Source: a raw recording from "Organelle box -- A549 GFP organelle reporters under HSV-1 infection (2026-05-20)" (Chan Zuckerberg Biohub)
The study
Live A549 human lung adenocarcinoma cells, each well carrying one GFP-tagged organelle marker, were either infected with mCherry-tagged herpes simplex virus 1 (HSV-1) at MOI 3 or left uninfected, and imaged on a spinning-disk confocal every 3 h. The collection allows organelles to be compared with and without virus.

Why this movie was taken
It is one of 16 infected fields of well C2 with the MAP4 marker; 9 uninfected fields come from well D2. Nobody chose it for what it shows. Top left: GFP-MAP4 (microtubules), a maximum projection that may not span the cells' whole depth. Top right: label-free phase, one plane. Bottom left: viral mCherry, which fills infected cells, one plane. Bottom right: Hoechst (DNA), one plane. There are 8 frames, at 0, 3, 6, 9, 12, 15, 18 and 21 h after virus was added; 0.349 µm per pixel. Fluorescence has fixed contrast and gamma 0.7, and the brightest parts can saturate. Bleaching, drift and focus are not corrected. Cells can move, divide or detach unseen between frames, and fields of one well may overlap.

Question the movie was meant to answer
After HSV-1 is added, do the microtubule marker, cell shape, nuclei and viral mCherry signal change over 21 h, and if so when and in which cells?

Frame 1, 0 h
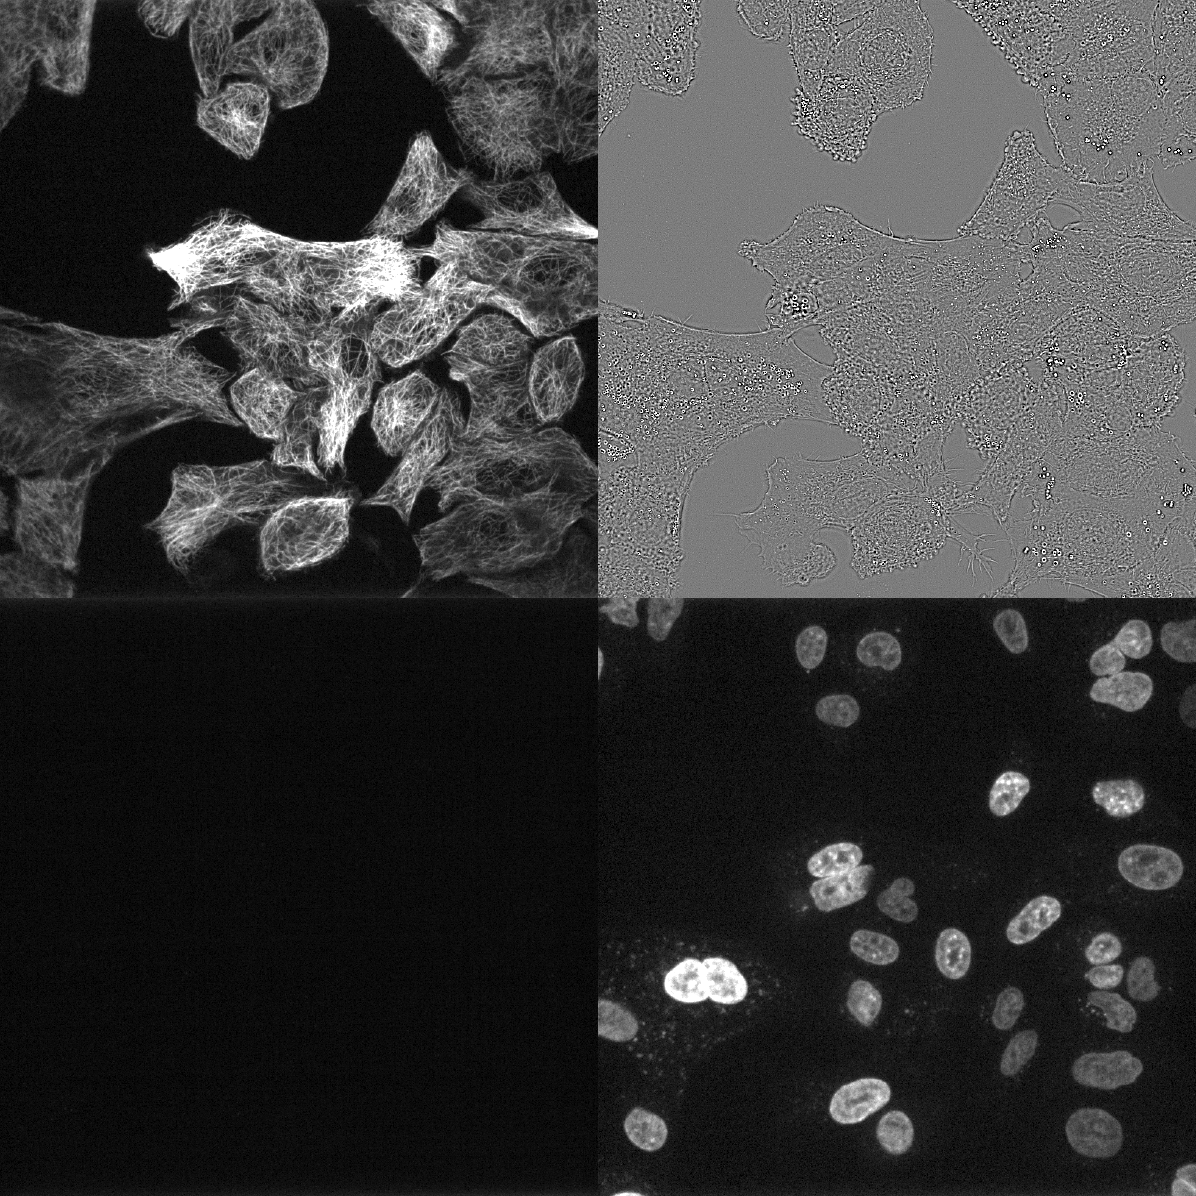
These A549 lung epithelial cells are in an uninfected-looking interphase state, growing as flat, adherent islands with open substrate between them. MAP4 binds along microtubules and helps stabilise them, so GFP-MAP4 reports the tracks that organise organelles, carry cargo and support cell shape. Here it resolves long filaments that fill the cytoplasm, curve around nuclei and run into protrusions; a few cells have a denser focus, probably near the centrosome. Brightness varies severalfold between neighbours, which probably reflects reporter level as well as cell thickness and filament packing, so each cell is best compared with itself later.

In other work, HSV-1 capsids ride dynein along microtubules to the nucleus, where viral genes are expressed and DNA is replicated, and late infection often rearranges both the microtubules and the chromatin. The experiment asks when that happens here, and in which cells. Viral mCherry is absent everywhere, as expected before viral expression; this cannot tell us which cells have already taken up virus.

Nuclei are mostly smooth ovals with textured chromatin, and I see no clear mitotic figure. One very large spread cell appears to hold two abutting, strongly Hoechst-stained nuclei, probably binucleate and polyploid; the puncta around them are of uncertain origin. Existing variation like this must not be mistaken later for a viral effect.

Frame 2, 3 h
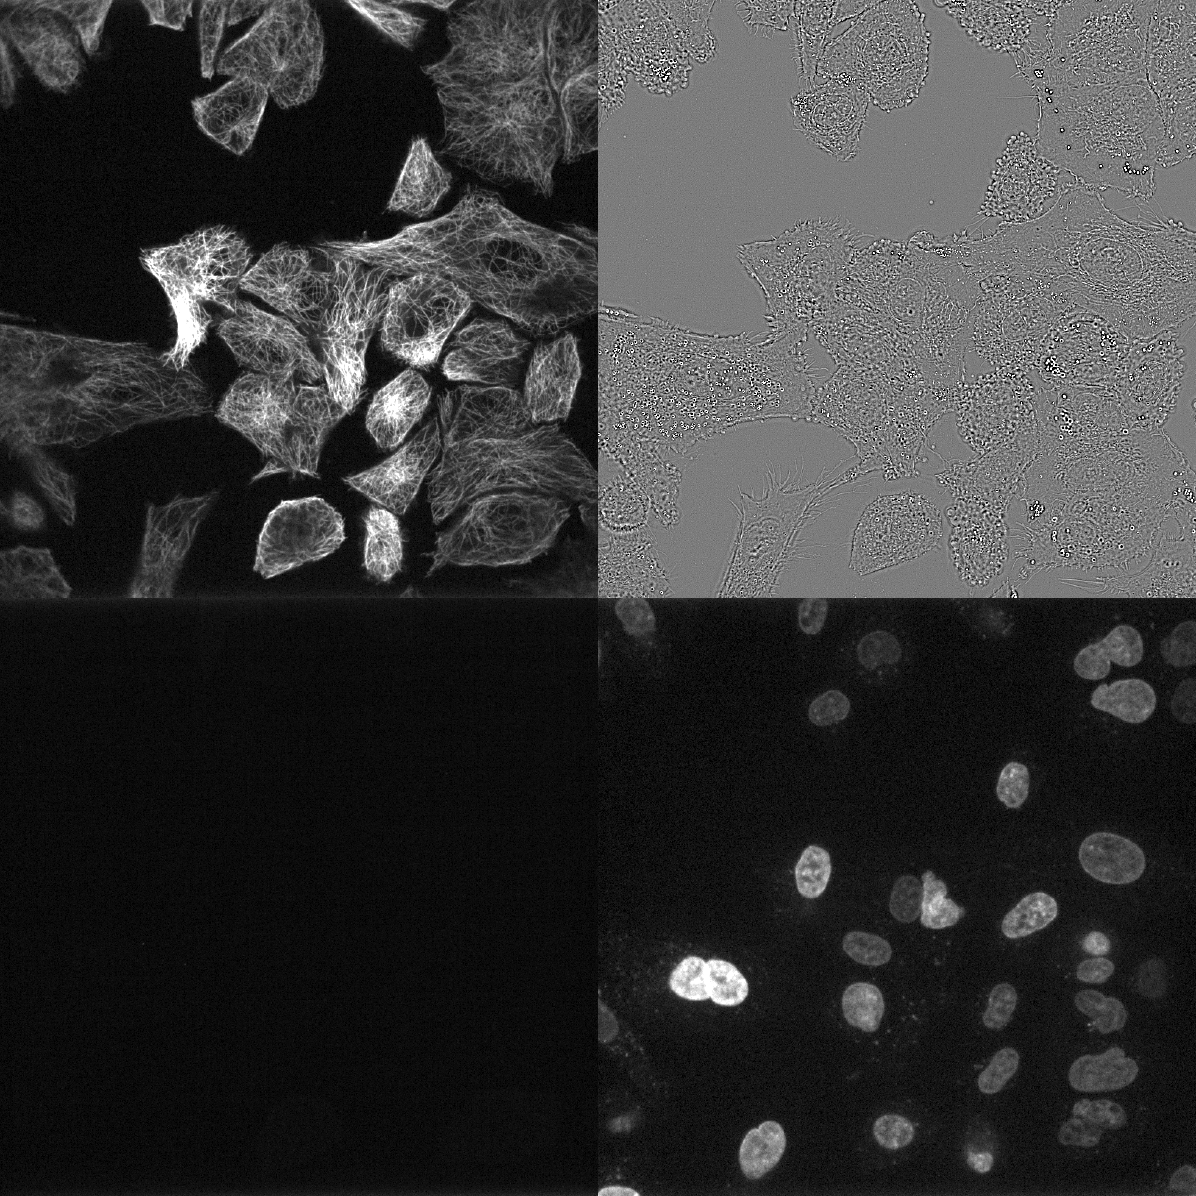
The cells are reshaping and beginning to pull apart while their microtubule networks stay intact. MAP4 still resolves continuous filaments reaching the cell margins. One cell above the central island keeps its nucleus in place but has drawn in its protrusions and become compact, and gaps have opened between several neighbours. Probably cell-cell contacts loosened as cells contracted or crawled. A cell low in the field appears to have migrated about 38 µm with its nucleus, although 3 h gaps make its identity uncertain. An uninfected field, in another well, is still a closed, spread sheet at 3 h, while other infected fields open gaps like these. Virus is therefore the likelier cause than ordinary A549 motility, though a difference in how the wells were handled is not excluded.

Viral mCherry is just emerging at the limit of detection: the oval cell below the island, the large cell at the island's lower edge and a spindle cell at the upper margin stand barely above background. HSV-1 gene expression has therefore probably begun in these cells, and may be under way unseen in others.

The giant cell's paired nuclei stay together, supporting binucleation. Most nuclei remain smooth; one near the lower island's edge, in one of the barely positive cells, now looks lobed, and a small cell with a patchy, bright nucleus has appeared nearby, perhaps stressed. Lobed nuclei also occur in uninfected wells, so neither establishes a viral effect.

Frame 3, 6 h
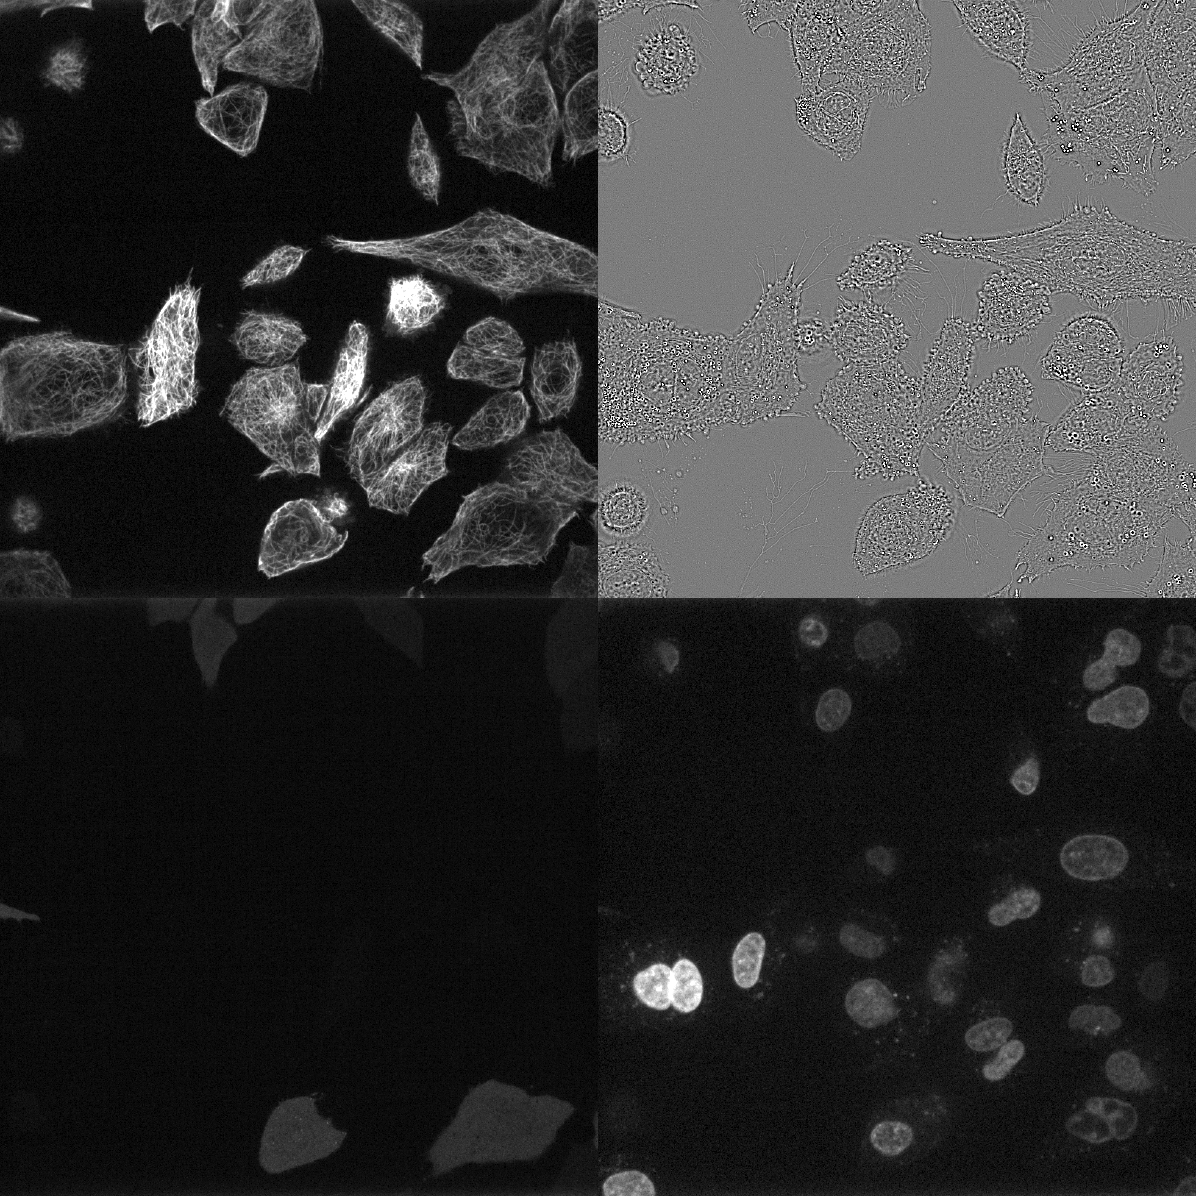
HSV-1 now drives clearly detectable gene expression in a minority of cells, while contraction spreads well beyond them. mCherry fills the oval cell below the island, the large cell at the island's lower edge and several along the field's upper margin, together about a sixth of the cell-covered area; most of the central island remains negative, perhaps because entry or expression is slower there.

Chromatin is changing in some of the same cells. A positive upper cell's nucleus has gone from smooth to rimmed with a bright clump, and one near the upper right edge and the lower-edge cell's already lobed nucleus show Hoechst-poor domains separated by brighter strands. Viral replication compartments displacing host chromatin probably explain this, though folded or multilobed nuclei could look similar.

MAP4 filaments persist in positive cells, bending around the margin or nucleus. The giant cell has withdrawn the broad process that joined it to the island, and many other mCherry-negative cells have contracted or rounded, trailing retraction fibres; one has left only fibres on the substrate, having migrated or detached. Uninfected cells stay spread in a near-continuous sheet at this age. Contraction is therefore probably a response to virus that starts before the reporter is visible, whether through low-level gene expression, incoming virion proteins or signals from infected neighbours.

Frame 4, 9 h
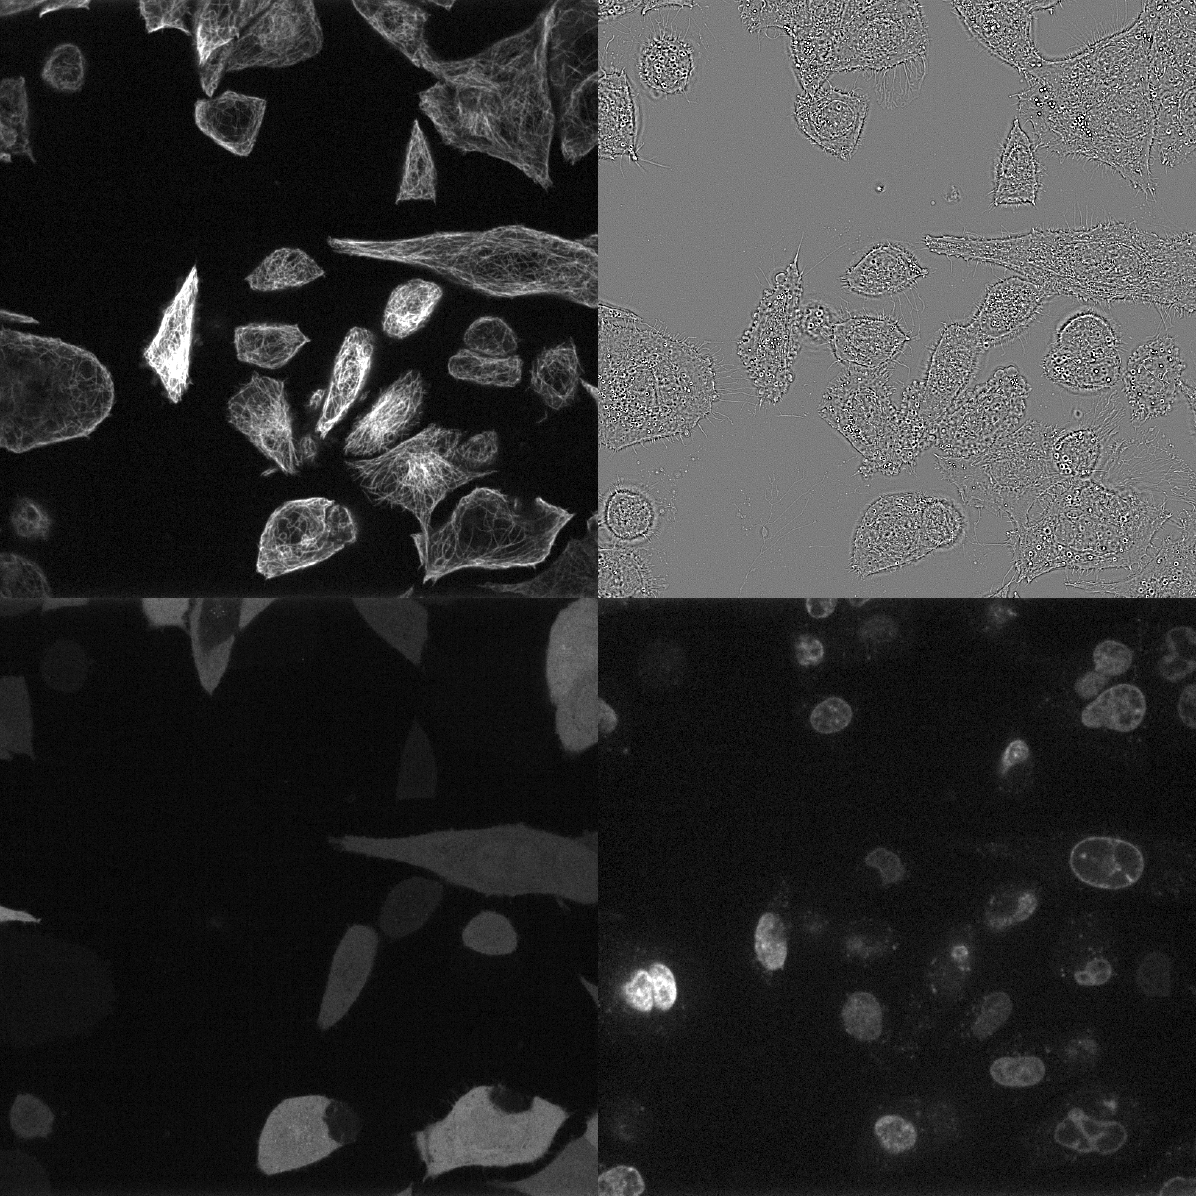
HSV-1 gene expression is spreading through the population in a staggered way. The cells positive at 6 h are brighter, and mCherry has appeared in the long spindle cell, the island's elongated cell and several others, with a faint signal in the giant cell; positive cells now make up about half of the cell-covered area. Touching neighbours still disagree: in one tight pair only the upper cell is clearly positive. Differences in viral dose or cell state probably set the delay; with another mCherry-expressing HSV-1 at MOI 5, onset likewise varied by more than 3 h between cells (PMC5671993).

The spindle cell gives the clearest nuclear evidence so far. Its smooth, textured nucleus has become a Hoechst-poor space about a fifth larger, with a bright rim and internal strand, as mCherry appeared, fitting replication compartments pushing host chromatin outward. The lower-edge cell's nuclear domains have also cleared further, which favours that explanation there.

Microtubules persist as distinct filaments. In the lower-edge cell MAP4 is concentrated along the margins, and the oval cell has looping filaments, so infection may be regrouping them. The brightest MAP4 cell narrowed while mCherry-negative, and a rounded cell respread as it turned dimly positive, so a cell's shape does not report how much viral protein it has made.

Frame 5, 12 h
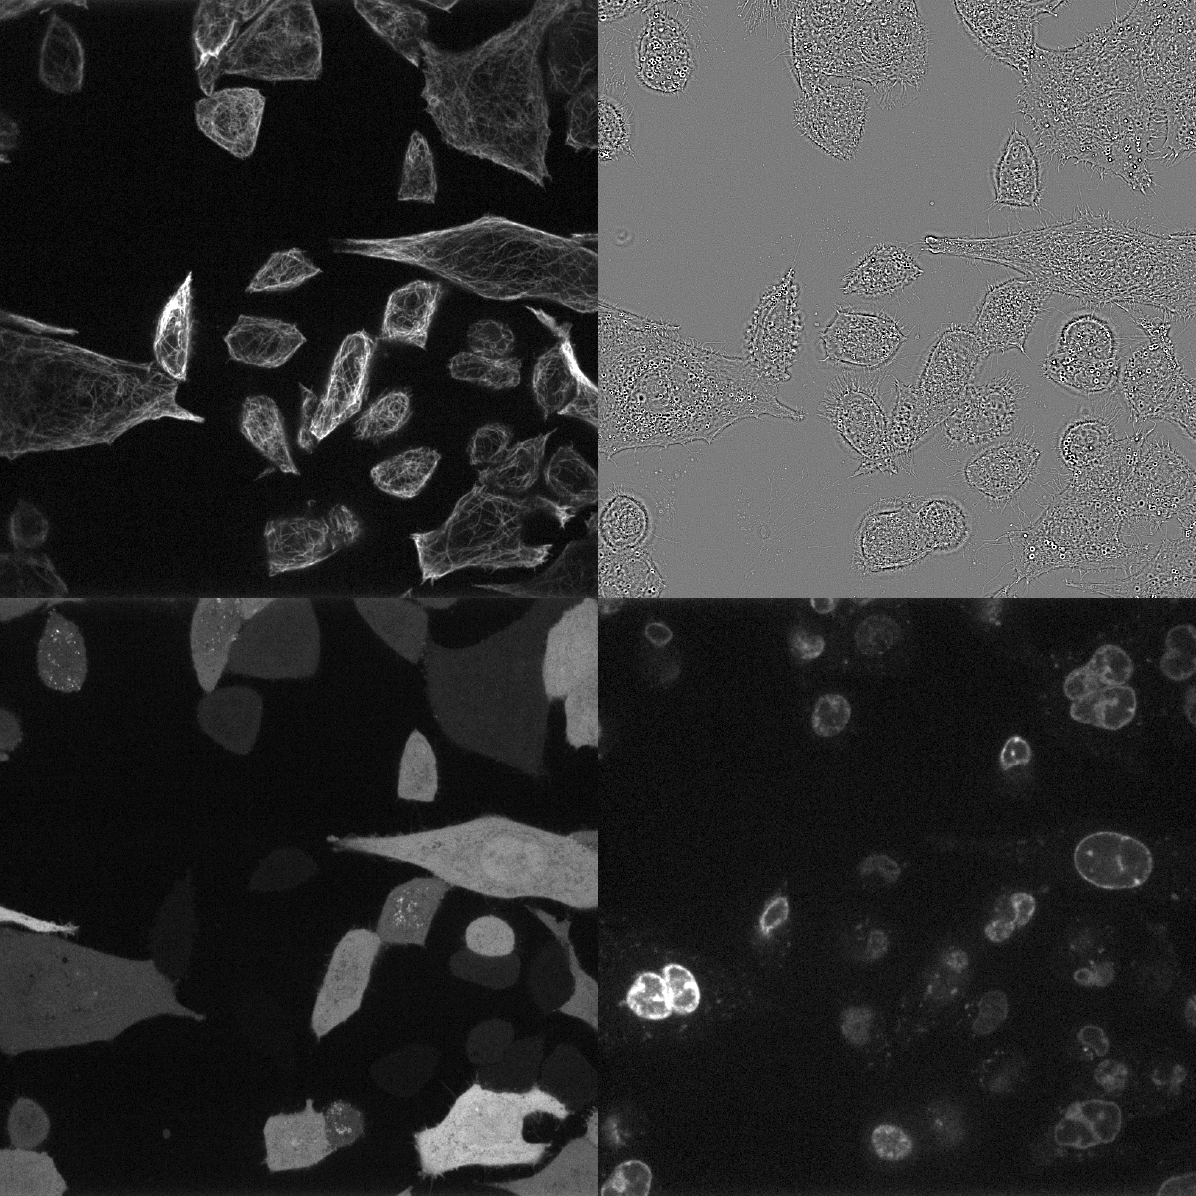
HSV-1 gene expression now reaches most of the population, and chromatin displacement is spreading with it. Clear mCherry appears in the large upper-right cell and in the lower partner of the tight pair, while the giant, spindle and small triangular cells brighten strongly; several central-island cells are still negative or barely positive. Puncta in a few positive cells could be reporter aggregates, vesicles or ingested debris.

The giant cell's paired nuclei and the upper-right cell's clustered nuclei have gained Hoechst-poor domains, consistent with growing replication compartments. The brightest MAP4 cell's textured nucleus has become a smaller, hollow ring while its mCherry is barely detectable, so nuclear change is probably ahead of reporter accumulation, though cell stress could shrink it too.

Microtubules bend and regroup but persist. The starburst-shaped cell has apparently retracted into a compact oval with a filament mesh, while the giant cell, whose mCherry has risen about ninefold since its first faint signal, has extended a protrusion again. Late gene expression and an intact network are therefore compatible with renewed spreading. Long filaments cross the lower-edge cell although it is the brightest cell for mCherry, so strong viral expression has not yet cost it its microtubules.

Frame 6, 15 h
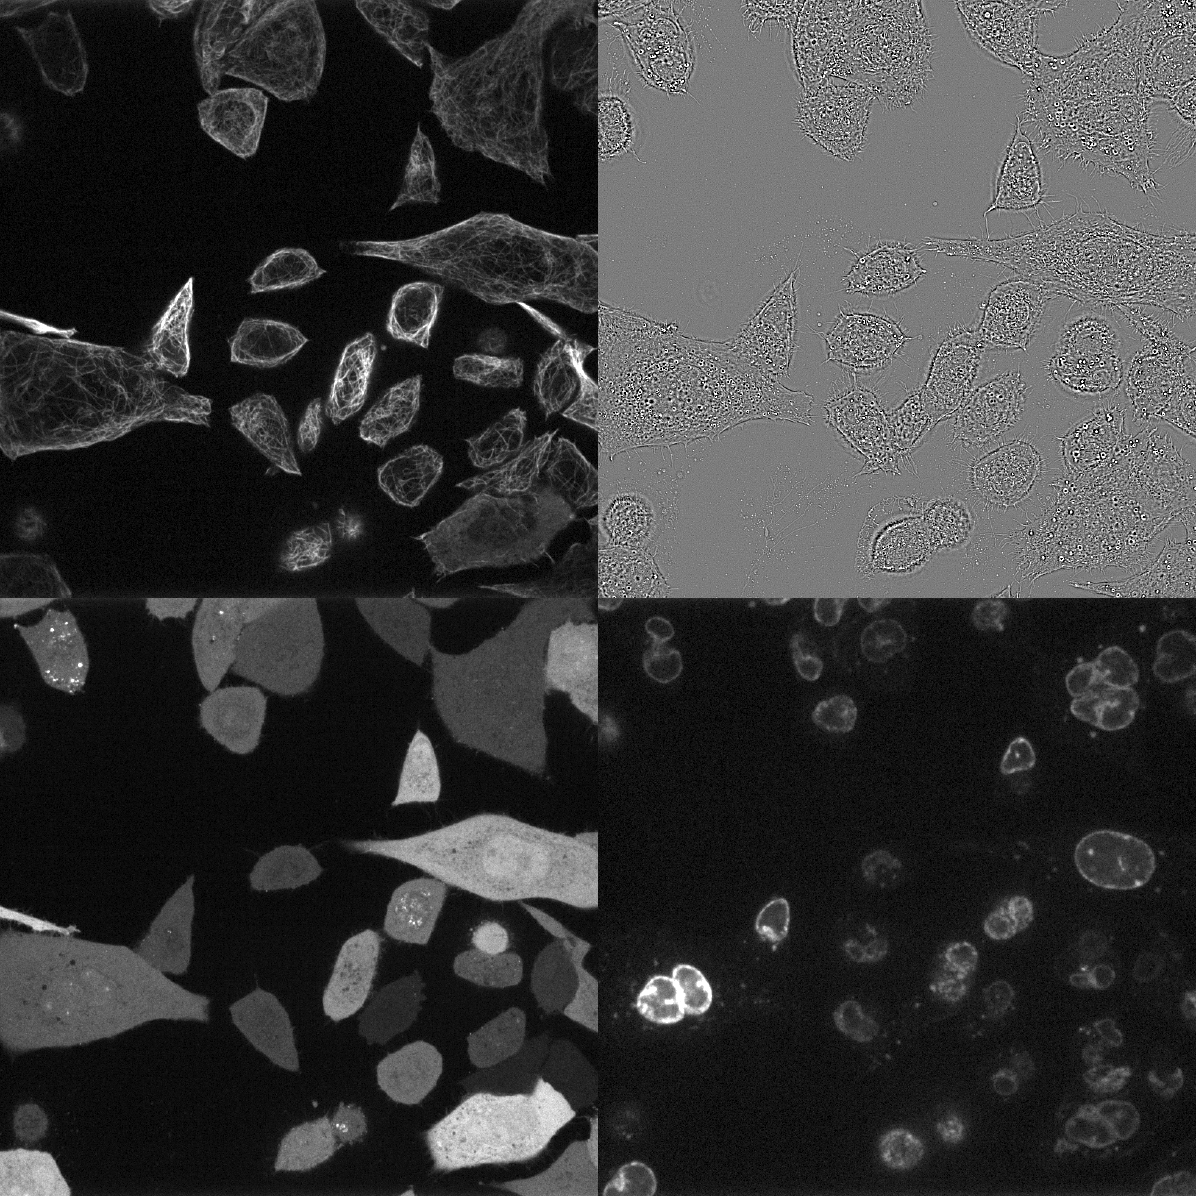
HSV-1 gene expression is now recruiting late cells, including parts of the central island: one of its tapered cells turns clearly mCherry-positive and a neighbour faintly so, while others still look negative. The brightest MAP4 cell also becomes clearly positive. Its nucleus, hollow and small at 12 h, has enlarged by about 40% with a bright rim as the cell respread, which favours viral chromatin displacement over the shrinkage from stress I considered, and supports nuclear change preceding strong reporter.

Microtubule organisation now collapses in one strongly positive cell. Within 3 h the lower-edge cell's filaments give way to diffuse MAP4; its area barely changes and its total MAP4 signal does not fall, so the protein has been redistributed rather than lost. MAP4 has probably detached, or the microtubules beneath it have disassembled. In Vero cells the viral protein ICP0 moves to the cytoplasm and dismantles the network (PMC2882321), a possible cause that this movie does not test. The upper cell of the tight pair has shrunk and lost its filament mesh, although rounding could lift it beyond the projection. The spindle cell, about 70% as bright in mCherry, retains long filaments, as do most positive cells, so the loss is not a general consequence of infection by this time. In several smaller cells, filaments gather around the periphery.

